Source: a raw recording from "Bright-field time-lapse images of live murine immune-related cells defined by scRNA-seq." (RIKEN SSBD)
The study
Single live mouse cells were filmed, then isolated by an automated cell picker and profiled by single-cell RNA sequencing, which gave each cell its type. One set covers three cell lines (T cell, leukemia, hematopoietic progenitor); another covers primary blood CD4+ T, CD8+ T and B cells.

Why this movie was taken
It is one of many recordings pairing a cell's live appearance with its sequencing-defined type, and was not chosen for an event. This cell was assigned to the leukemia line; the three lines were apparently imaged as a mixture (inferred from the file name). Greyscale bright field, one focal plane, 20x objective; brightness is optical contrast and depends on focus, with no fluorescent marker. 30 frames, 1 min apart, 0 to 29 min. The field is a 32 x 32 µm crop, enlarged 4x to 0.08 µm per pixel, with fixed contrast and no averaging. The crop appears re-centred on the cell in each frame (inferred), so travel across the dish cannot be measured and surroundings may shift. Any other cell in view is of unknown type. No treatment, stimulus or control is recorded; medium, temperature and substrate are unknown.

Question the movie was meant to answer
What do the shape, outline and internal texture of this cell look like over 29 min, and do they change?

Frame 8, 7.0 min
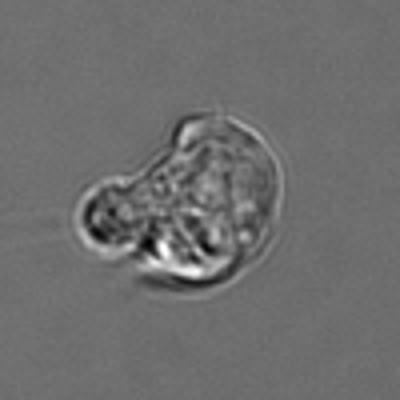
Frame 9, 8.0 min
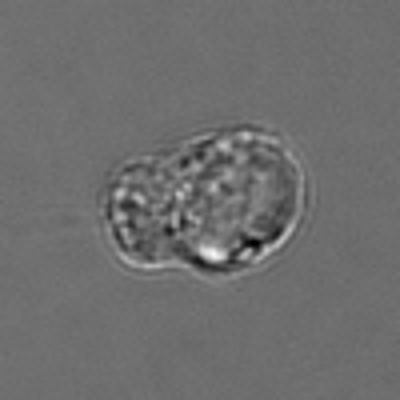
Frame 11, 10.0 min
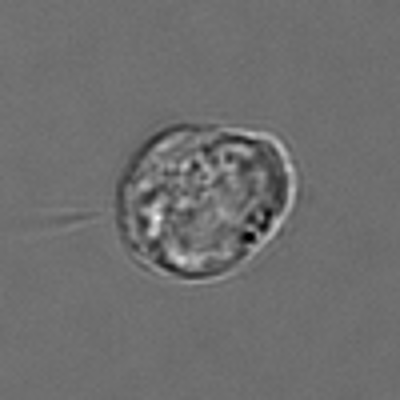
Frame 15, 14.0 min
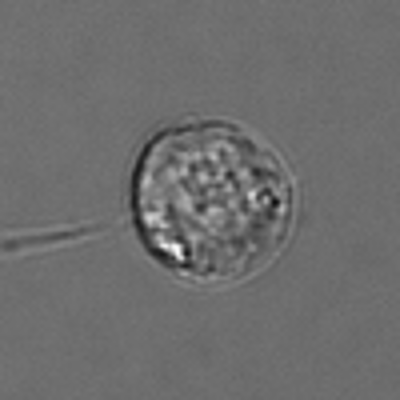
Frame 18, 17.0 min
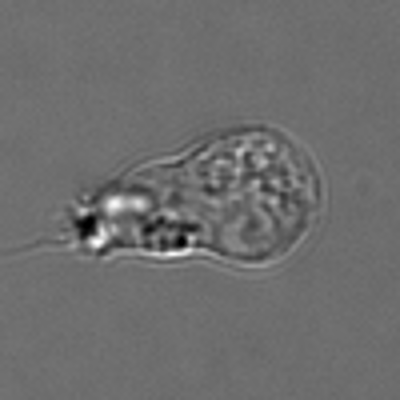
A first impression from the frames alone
Contents appear to circulate in one direction during the pause, bringing granules to the future front before it forms. A dark granule cluster starts on the front flank (10-12 min), a cluster is on the opposite lower flank by 13-14 min, and it reaches the tether side by 15-16 min. That is a similar sense of movement at each step and about a third of a turn in total. A smaller dark group near the old front seems to shift in the same sense (12-14 min). The fibre base stays put and the outline hardly changes. If the clusters are the same objects, the interior, or interior plus cortex, rotates relative to the tether, and the granules arrive 1-3 min before the cone. Inference: this may be cortical or cytoplasmic flow, or repositioning of a centrosome-linked organelle cluster that precedes repolarisation. Identity between 12 and 13 min is uncertain because contrast flips from dark to bright.

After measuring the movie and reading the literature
Paused cell's contents jostle but do not circulate
In one leukemia cell that paused as a ball, texture shifted one way from minute to minute, but the shift did not build up into a turn of the contents, and some granules were already near the future front, so circulation before repolarisation is not shown.

The test that circulation needs came out against it. If contents turn steadily, the shift must grow with the interval. In this cell the best shift is 12 degrees over one minute but 0, 2 and 10 degrees over two, three and four minutes, where 24, 36 and 48 are expected. The same test recovers a synthetic turn in 200 of 200 trials and finds a real one in a T cell of the dataset: 8, 22, 38 and 48 degrees over one to four minutes. Restricting our cell to 12-15 min gives only 12, 14 and 20 degrees. This is one cell and one pause.

The sightings behind the proposal are nevertheless there. The cell rounds at about 10 min with a thread on its left and extends a cone along it at 16 min. Dark granules lie at the lower right at 10-12 min; from 13 min that sector is emptier and a strong cluster lies at the lower left, later beside the cone. Texture falls in one sector and rises in the next in the same minute, and a second dark group shifts in the same sense. The one-minute bias beats 300 null trials and survives leaving out any interval. However, the interval was chosen after seeing it, 10-12 min alone fails its null, and 7 of 25 windows of this movie show a similar bias, in both directions.

Identity of the cluster also fails as a claim. Joining the two clusters needs a jump of at least 43 degrees with inversion from dark to bright. Bright granules already lay on the tether-side flank at 110-164 degrees at 10-12 min, so nothing need have been brought there. In the T cell a bright granule fades and returns within minutes: one focal plane and one-minute sampling can create such gaps. Enlargement and re-centring cannot rotate the image.

No repeat was found in 5 other movies, and none includes a comparable reversal. A rounded leukemia cell shows a turn signature in 0 of 25 windows; the turning T cell stayed round in the frames viewed. Neither supports a link with repolarisation, and neither tests it.

The record is silent. The nearest opened paper reports leukocyte centrosomes shifting around the nucleus; lysosomes are reported at the rear of polarised leukocytes.

Verdict: contents rearranged back and forth, with focus changes; no circulation. A single edge cluster moving to the future front is not excluded, but cause, granule identity and timing relative to polarity are untested.

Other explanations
1. Transfer of one peripheral granule cluster to the future front while the rest does not turn: about 0.1. For: matched sector loss and gain. Against: jump of at least 43 deg, contrast flip, pre-existing granules. The lag test addresses bulk turning and does not exclude this.
2. Rolling of the whole cell about a tilted axis: about 0.1. For: could give contrast flips and quickly lose texture from focus, which weakens long-lag correlation. Against: unrotated texture correlation persists over 3 min (0.52 at 11-14 min) and half-cells disagree. One focal plane cannot exclude a brief roll at 12-13 min.
3. Steady one-way circulation of the interior, as claimed: about 0.03. Against: lag test.
4. Pure focus or random texture change with no motion: about 0.02. The one-minute bias exceeds 300 null trials, but the interval was chosen after seeing it, and similar windows occur elsewhere.
5. Processing: no averaging or projection and no dropped frames per the record; 4x bicubic enlargement cannot turn texture; fixed contrast; re-centring shifts but does not rotate, although small errors in the fitted centre and radius could distort the polar map and add to one-minute shifts. The single focal plane and one-minute sampling could produce the apparent cluster jump.

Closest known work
Nearest opened: PMC4197085 (passages): the centrosome of leukocytes migrating in medaka shifts continuously round the nucleus between front and back. Same: angular movement of an internal marker in a motile leukocyte. Differs: labelled centrosome, wound-directed, no rounded pause.
PMC8184920 (passages) and PMC13503823 (passages): lysosomes/endo-lysosomes gather at the uropod of polarised dendritic and T cells. Same: organelles placed by polarity. Differs: rear, whereas unidentified granules here lie by the new front.
PMC9179490 (passages): cites work in which the centrosome reorients on average 12 s after a new pseudopod. Differs: Dictyostelium, opposite order to the claim.
PMC8595366 (abstract only): multi-step repolarisation of HL60 cells in channels; no granule circulation in the abstract.
PMC12387757 (abstract only): clockwise nuclear rotation in isolated epithelial cells.
What is left as new: no established result; only an unproven single sighting of granules beside a future front.

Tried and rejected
My first reading, a likely one-way turn of 12 deg/min, was withdrawn after the lag test. Contrast-blind correlation gave mixed signs. Longest same-sign run was rejected as a test: two other movies reach 7. Rigid rotation by half-cells failed. Patch matching barely beat its null, although it recovers a synthetic 15 deg turn as 14.3. An outline that cut off part of the cell at 14 min was replaced. Not possible here: finer time steps, z-stacks, organelle labels, a second reversal.

